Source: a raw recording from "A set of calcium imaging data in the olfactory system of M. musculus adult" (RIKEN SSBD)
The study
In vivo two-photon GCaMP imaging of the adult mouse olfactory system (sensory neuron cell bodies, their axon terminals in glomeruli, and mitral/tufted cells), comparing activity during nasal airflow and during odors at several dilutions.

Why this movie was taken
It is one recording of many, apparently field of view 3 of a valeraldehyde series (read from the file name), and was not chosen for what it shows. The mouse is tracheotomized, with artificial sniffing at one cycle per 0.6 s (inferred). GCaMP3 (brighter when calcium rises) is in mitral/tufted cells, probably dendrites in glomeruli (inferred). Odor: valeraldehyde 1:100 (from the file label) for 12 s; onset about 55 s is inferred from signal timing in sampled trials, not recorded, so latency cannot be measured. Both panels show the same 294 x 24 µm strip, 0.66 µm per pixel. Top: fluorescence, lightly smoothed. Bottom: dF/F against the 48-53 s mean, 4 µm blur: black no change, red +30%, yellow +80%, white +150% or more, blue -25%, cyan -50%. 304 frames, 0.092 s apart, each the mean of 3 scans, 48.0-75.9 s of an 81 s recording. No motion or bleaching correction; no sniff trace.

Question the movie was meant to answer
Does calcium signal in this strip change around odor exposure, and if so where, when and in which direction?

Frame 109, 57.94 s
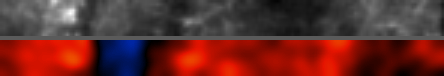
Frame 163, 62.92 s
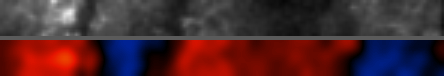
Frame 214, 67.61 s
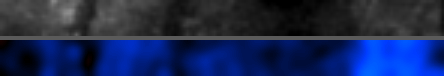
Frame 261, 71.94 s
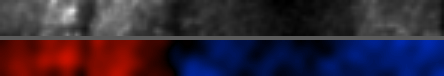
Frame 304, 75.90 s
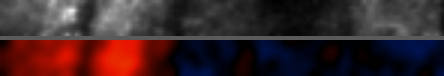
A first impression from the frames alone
Slow post-odor growth of the sniff-locked response in a tuft that had lost its rhythm during odor. Seen in frames: this patch is about 10-17% below its mean with almost no rhythm late in the odor. Its sniff peaks then grow over about 5 s, from -6% at 67.89 s to about 59% near 73.3 s. Swings are still about 35% at 75.90 s, against about 15% before odor. Troughs return toward the mean (71.85 s), so much of the gain is in pulse size rather than a fixed brightness offset. Established: rebound after inhibition is usually strongest soon after release and then decays. Inference: a response that grows over several sniffs and lasts at least 8 s looks more like a slow change in airflow gain, through recovery of sensory terminals, lifted presynaptic inhibition or short-term potentiation. According to the summary, late growth occurs in two of three other trials with variable timing. Slow focal drift or lingering odor could contribute.

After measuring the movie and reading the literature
Silenced smell-input patch recovers slowly, then overshoots
In three of four repeats in one mouse, a patch of olfactory bulb that fell nearly silent during a strong odor took about 3 to 6 seconds after the odor to come back, and then pulsed with each artificial sniff about 2.5 to 3.5 times more strongly than before the odor.

The causes proposed below were not tested: no blank-air trial, odor trace, glutamate signal or calcium-insensitive marker comes with these files.

The strip crosses several patches of mitral/tufted dendrites, probably separate glomeruli, under a constant 0.600 s sniff cycle. One patch, T, brightens at odor onset, collapses within about two seconds, and then sits about 11% below baseline with almost no rhythm. The first reader's observation holds: sniff peaks climb from -6% at 67.9 s to +59% at 73.3 s, and in untransformed fluorescence the swing grows from 22% to about 60%, against 21% before odor. One amendment: the floor rises too, to about +10-19%.

Late enlarged pulses occur in 3 of 4 trials, 2.5-3.5 times pre-odor size, and not in trial 1 (ratio 0.9). Mean brightness leaves its baseline range at 72.7, 71.9 and 69.7 s in trials 2, 3 and 5, about 3-6 s after odor. Recovery comes earlier in later files, but the field and baseline brightness also changed, so I do not claim a trend.

In trial 5 the left patch is enlarged at once and then flat, while middle and right do not exceed their pre-odor swings. That excludes a nose-wide airflow change and optical spill-over. Image shift is at most 0.35 px and swing relative to brightness nearly doubles, so focus or display is an unlikely cause. The excerpt ends at 75.9 s, so duration is unknown.

Timing is suggestive only. In trial 5 T's pulses come 25-39 degrees (40-65 ms) earlier relative to the left patch than before odor (p 0.006-0.02), even when still near pre-odor size. Trial 3 agrees in direction but is mostly not significant (p 0.02-0.14); trials 1 and 2 have too little pre-odor rhythm. Against the middle patch the trial 5 shift fades late (p 0.27). The left patch itself returns to its pre-odor phase after odor, so matching it does not prove odor drive.

My preferred account, at 45%, is a sensitive input adapted or overdriven by strong odor that recovers slowly and then responds strongly, perhaps helped by residual valeraldehyde. Printed glutamate imaging shows adaptation in the most sensitive glomerulus and weaker inhalation locking at high concentration. The main rival, 30%, is release from inhibition, as proposed for OFF responses in mouse glomeruli, the nearest known result. The first reader named terminal recovery and lifted inhibition under an airflow-gain heading; recovery is plausible, airflow gain in T alone (20%) is not excluded.

The source paper was not found. The kind of event is known; what I did not find in print is its sniff-by-sniff delay and overshoot.

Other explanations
1. Release of lateral or presynaptic inhibition, with slow circuit recovery or OFF response. About 30%. For: mouse bulb OFF responses are printed and their authors favour this; dark-gap-subtracted T rhythm is near antiphase in odor (sensitive to over-subtraction). Against simple rebound: 3-6 s delay, none in trial 1.
2. Slow growth of clean-air (airflow) gain in T alone. About 20%. For: swing grows more than mean; phase evidence against it is significant only in trial 5. A nose-wide airflow change is excluded, since neighbours in the same frames do not grow alike.
3. Focus or in-plane drift. Under 5% within a trial (shift at most 0.35 px; swing/mean ratio nearly doubles; neighbours stable). No calcium-insensitive channel exists to close this. Between trials it is live: field shift about 2 px from trial 1 to 5, T baseline 0.192 to 0.276.
4. Spill-over from the left patch. Under 3%: left swing flat while T grows, dark gap between.
5. Display, averaging, excerpting. Under 3% for the growth: gray and colour agree, scale fixed within a movie, 0.6 s cycle covers 6.5 averaged frames. The detector offset and 4 µm blur affect dF/F size, not the swing/pre ratio. The cut at 75.9 s hides how long it lasts and whether trial 1 recovers later.

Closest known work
Nearest: PMC13066794 (opened, passages), mouse glomerular mitral/tufted imaging. Same: OFF activity inverted relative to ON and lasting many seconds. Differs: population angles and decoding; no sniff-resolved growth, delay or phase in passages read.
PMC8059884 (opened, passages), glutamate onto mitral/tufted dendrites. Same: adaptation in the most sensitive glomerulus, loss of inhalation locking at high concentration. Differs: shorter odor; no delayed post-odor overshoot in passages read.
PMC4585128 (opened, passages): 30 s odor lowers later responses for minutes, attributed to peripheral adaptation; no overshoot.
PMC6397952 (opened, passages): immediate concentration-decrement responses.
PMC3610170 (opened, passages): offset responses from sniff bursts; excluded here by a constant 0.600 s cycle.
PMC4672005, PMC4219419, PMC9352350: opened, nothing on this in passages read. PMC3761593 (Patterson 2013, odor afterimage): not in the collection.
LEFT AS NEW: the sniff-by-sniff time course (3-6 s delay, then 2.5-3.5-fold swings) in one patch; the phase advance is tentative.

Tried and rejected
Nose-wide airflow gain: rejected by same-frame patches. Within-trial motion or focus: unlikely. Spill-over: rejected. Changed sniff rate: 0.599-0.601 s in all four trials. My own earlier claims corrected: trial 2 recovery 72.7 s not 74.3 s (contaminated baseline, a check vs 34); 'phase advance in both measurable trials' narrowed to significant in one; 'suppressed about 1 s in trial 5' replaced by mean crossing 2.4-2.6 s after odor. The a check amplitude thresholds were also inflated by odor onset and are not used. Trend of faster recovery with trial number (n = 4, one trial missing) not claimed: field position and baseline changed too.

